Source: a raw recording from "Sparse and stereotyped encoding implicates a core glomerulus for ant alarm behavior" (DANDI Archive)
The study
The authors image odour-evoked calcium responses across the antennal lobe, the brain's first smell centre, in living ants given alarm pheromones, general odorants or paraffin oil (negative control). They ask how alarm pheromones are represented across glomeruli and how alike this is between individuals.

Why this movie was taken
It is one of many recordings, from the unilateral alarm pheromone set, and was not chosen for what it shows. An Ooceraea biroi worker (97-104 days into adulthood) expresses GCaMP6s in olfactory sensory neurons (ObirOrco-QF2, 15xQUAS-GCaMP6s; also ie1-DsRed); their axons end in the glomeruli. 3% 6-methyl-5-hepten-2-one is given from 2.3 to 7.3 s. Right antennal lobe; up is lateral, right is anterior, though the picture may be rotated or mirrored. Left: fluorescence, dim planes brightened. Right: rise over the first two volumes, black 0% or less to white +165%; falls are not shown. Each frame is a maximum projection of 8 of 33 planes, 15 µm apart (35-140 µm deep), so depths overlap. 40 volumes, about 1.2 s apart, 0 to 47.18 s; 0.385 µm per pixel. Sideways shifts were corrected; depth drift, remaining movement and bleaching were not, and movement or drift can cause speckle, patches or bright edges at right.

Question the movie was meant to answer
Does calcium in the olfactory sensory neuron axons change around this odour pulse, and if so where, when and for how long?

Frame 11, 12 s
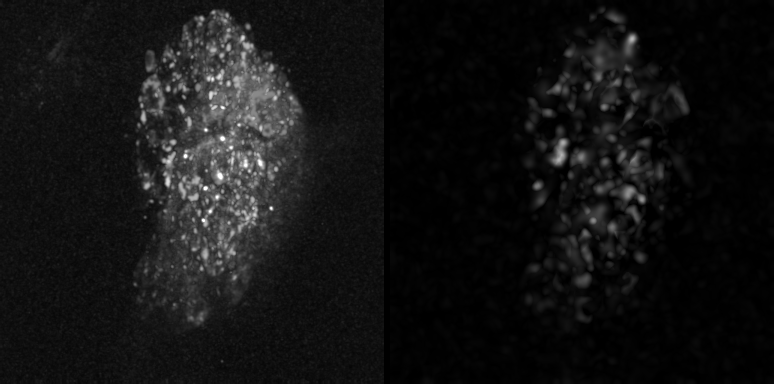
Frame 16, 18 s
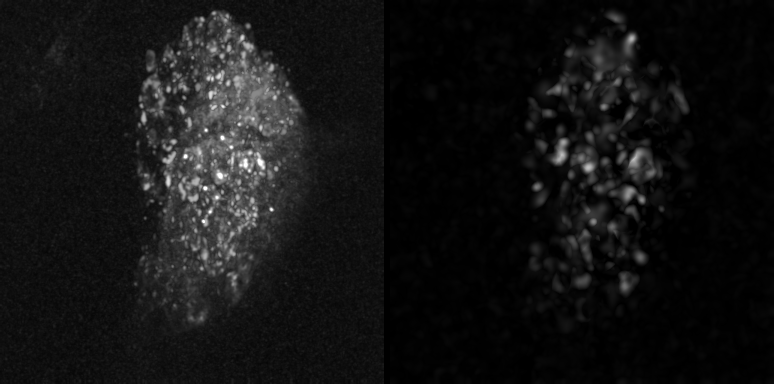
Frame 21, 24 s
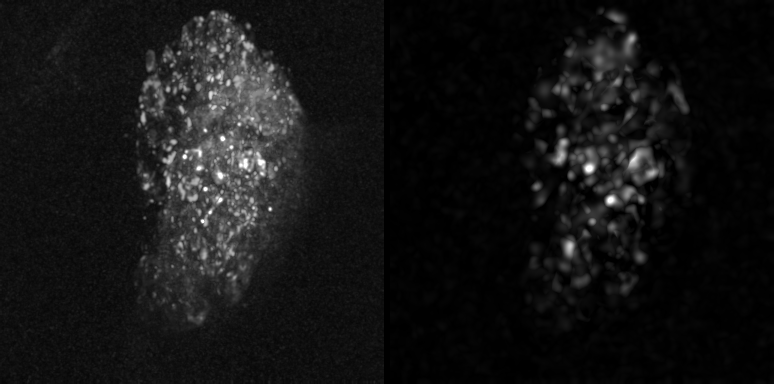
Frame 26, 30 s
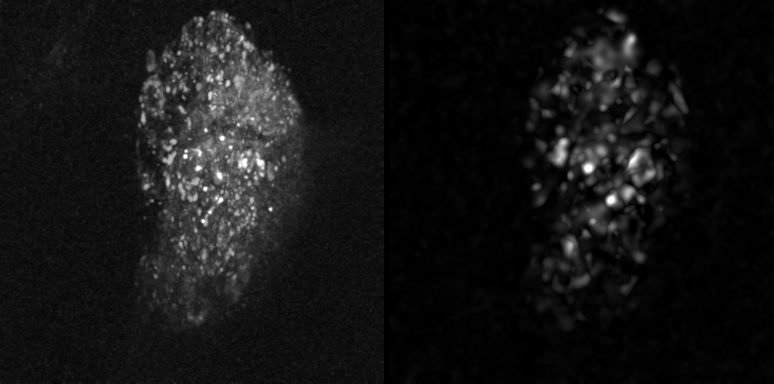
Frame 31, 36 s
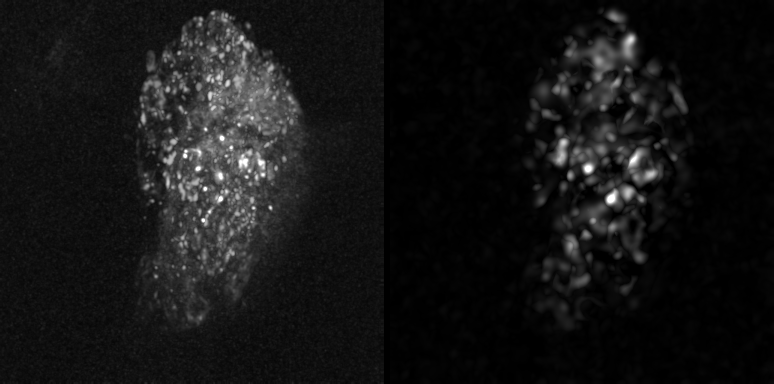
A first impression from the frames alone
Sensory axons of one glomerulus take up calcium mainly after the pulse and keep it raised for almost 40 s. Seen: this glomerulus is faint during the pulse, climbs from about 7-8 s, steepens at 13-16 s, holds about 65-70% at 24-36 s and is still raised at 47 s. The notes report a matching late rise in a repeat trial, in three other ants given this odour, and almost none after 4-methyl-3-heptanone. Established: receptor-neuron axons can keep raised calcium after odour offset, but onset usually comes much sooner. Inference: slow odour arrival or retention at the sensilla, weakly activated receptors, slow calcium clearance or presynaptic facilitation could give a late tonic channel, useful for keeping an ant alert.

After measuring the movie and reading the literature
One ant smell centre switches on late, stays on
In all five recordings of four ants given the same alarm scent for five seconds, one small unit of the brain's first smell centre brightened mostly after the scent was switched off and was still bright at the end about 40 seconds later, although late arrival or lingering of the scent could explain the timing.

Untested first: no paraffin-oil trial, no odour trace at the antenna, no single-plane data and no concentration-matched odours were available, so odour specificity rests on one comparison and the cause of the slowness on none.

In 5 of 5 movies of 6-methyl-5-hepten-2-one, from 4 of 4 ants, receptor-neuron axons in one glomerulus of the anterior-central antennal lobe gain calcium mainly after the nominal 5 s pulse and stay raised to the end. In the main movie the signal is 15-19% during the pulse (surround 10-13%), climbs at 8-13 s, steps up at 14.5-15.7 s, plateaus near 60% and is 49% at 47 s.

The main movie alone would not convince. It drifts throughout, the trace follows the drift (r=-0.87), no late frame matches baseline depth, and three other spots step up late without repeating. Projection of sparse planes and taking the largest dF/F could produce such a rise there. Across movies they do not explain it: in a position-blind ranking on the fluorescence panel this glomerulus is the top late riser in 5 of 5, narrowly in rec_16002660 (0.36 v 0.33), and the rise survives in frames matched to baseline depth in 4 of 4 movies that allow it. Matching lowers one amplitude from 0.51 to 0.37, so drift inflates size. In one ant the ring of boutons is visible beforehand and brightens in place. The site does not rise in 1 of 1 4-methyl-3-heptanone trial, same ant, though a spot about 20 px away does.

Part of the lateness belongs to the rig. The same ant's strongest 4-methyl-3-heptanone glomerulus starts only at 6.0 s, half-rise 8.5 s; a later paper from the laboratory takes frames 1-5 as baseline and 9-14 as peak. Beyond this, the present glomerulus is slower (half-rise 10.9-16.9 s; 90% at 21.8-33.9 s) and ends at 68-90% of peak against 29%. The indicator can fall within the clip.

The rest could lie in the odour (adsorption, lingering, 3% or 12% against 48%) or in the neurons (slow receptors, sustained firing, slow clearance). I found no secure fast glomerulus in the same trials to time delivery. The alerting channel is speculation.

Nearest opened paper: Drosophila receptor axons show prolonged and off calcium responses, but positive ones returned to baseline within 20 s. Left as new is the time scale in this ant glomerulus, unless the source paper, which is not open and probably plots this glomerulus, already says so.

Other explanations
(1) Depth drift brings the glomerulus into the planes. For: strong drift in the main movie; correlations -0.87 (main), -0.75 (rec_16003551); non-repeating late steps. Against: top late riser in 5 of 5 movies and depth-matched rise in 4 of 4 matchable; in-place brightening. Inflates amplitude; about 5% as the whole explanation. 
(2) Slow arrival or residual odour. For: even the fast glomerulus responds 3.7 s after nominal onset; 3% against 48%. Against, weakly: 12% not clearly faster (12.1 s against 10.9-16.9 s), 1 ant only. No secure fast glomerulus in the same trials as a delivery clock. About 50%. 
(3) Slow, tonic receptor neurons or slow axonal calcium clearance. For: the 4-methyl-3-heptanone glomerulus decays within the clip, so the indicator can follow a fall. Against: that is a different receptor, odour and dose, n=1. About 30%. 
(4) Spontaneous, air-puff or arousal activity. For: no paraffin trial seen. Against: 5 of 5 with this odour, 0 of 1 with the other, and receives the same puff. About 10%. 
(5) Presynaptic facilitation: untested.

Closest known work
Nearest opened: PMC5960692 (passages): Drosophila receptor-neuron axon calcium falls into on, off and prolonged classes (medians 25, 44, 27%), odour-specific, with near-rectangular pulses checked by photoionisation. Same: receptor-axon calcium following or outlasting odour. Differs: positive responses fell rapidly and reached baseline within the 20 s recording; here it rises for over 10 s and lasts to the end of the clip. Left as new: only this time scale, in this ant glomerulus. 
PMC11265976 (passages): same laboratory, ant, indicator and rig; focal glomerulus traces at 48%; 3-hexanone in PG_b declines more slowly with age. In the passages read, no late response to 6-methyl-5-hepten-2-one; peak window frames 9-14 misses most of this plateau. 
PMC10334690 (source; tried, not open): same recordings, content unverified; could remove all novelty. 
PMC3499765 (passages): fly receptor-neuron dynamics differ by receptor type on far shorter time scales. 
PMC9941220 (passages): alarm behaviour of this ant; no neural data in the passages read.

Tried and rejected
Reading all late bright spots in the main movie as responses: three do not repeat in the same ant's second trial at comparable size or time. The 2.4 s lobe-wide rise as a response: rejected, it comes with a frame-correlation drop to 0.91 at nominal odour onset. A fast glomerulus in the same trials as a delivery clock: searched, none secure. Silence to 4-methyl-3-heptanone near this site: not claimed, since a spot about 20 px away (147,260) rises to it at 5-7 s and depths overlap. ROIs were first chosen on the late rise, which is circular; the position-blind ranking replaced that. Searches found no report of this response.

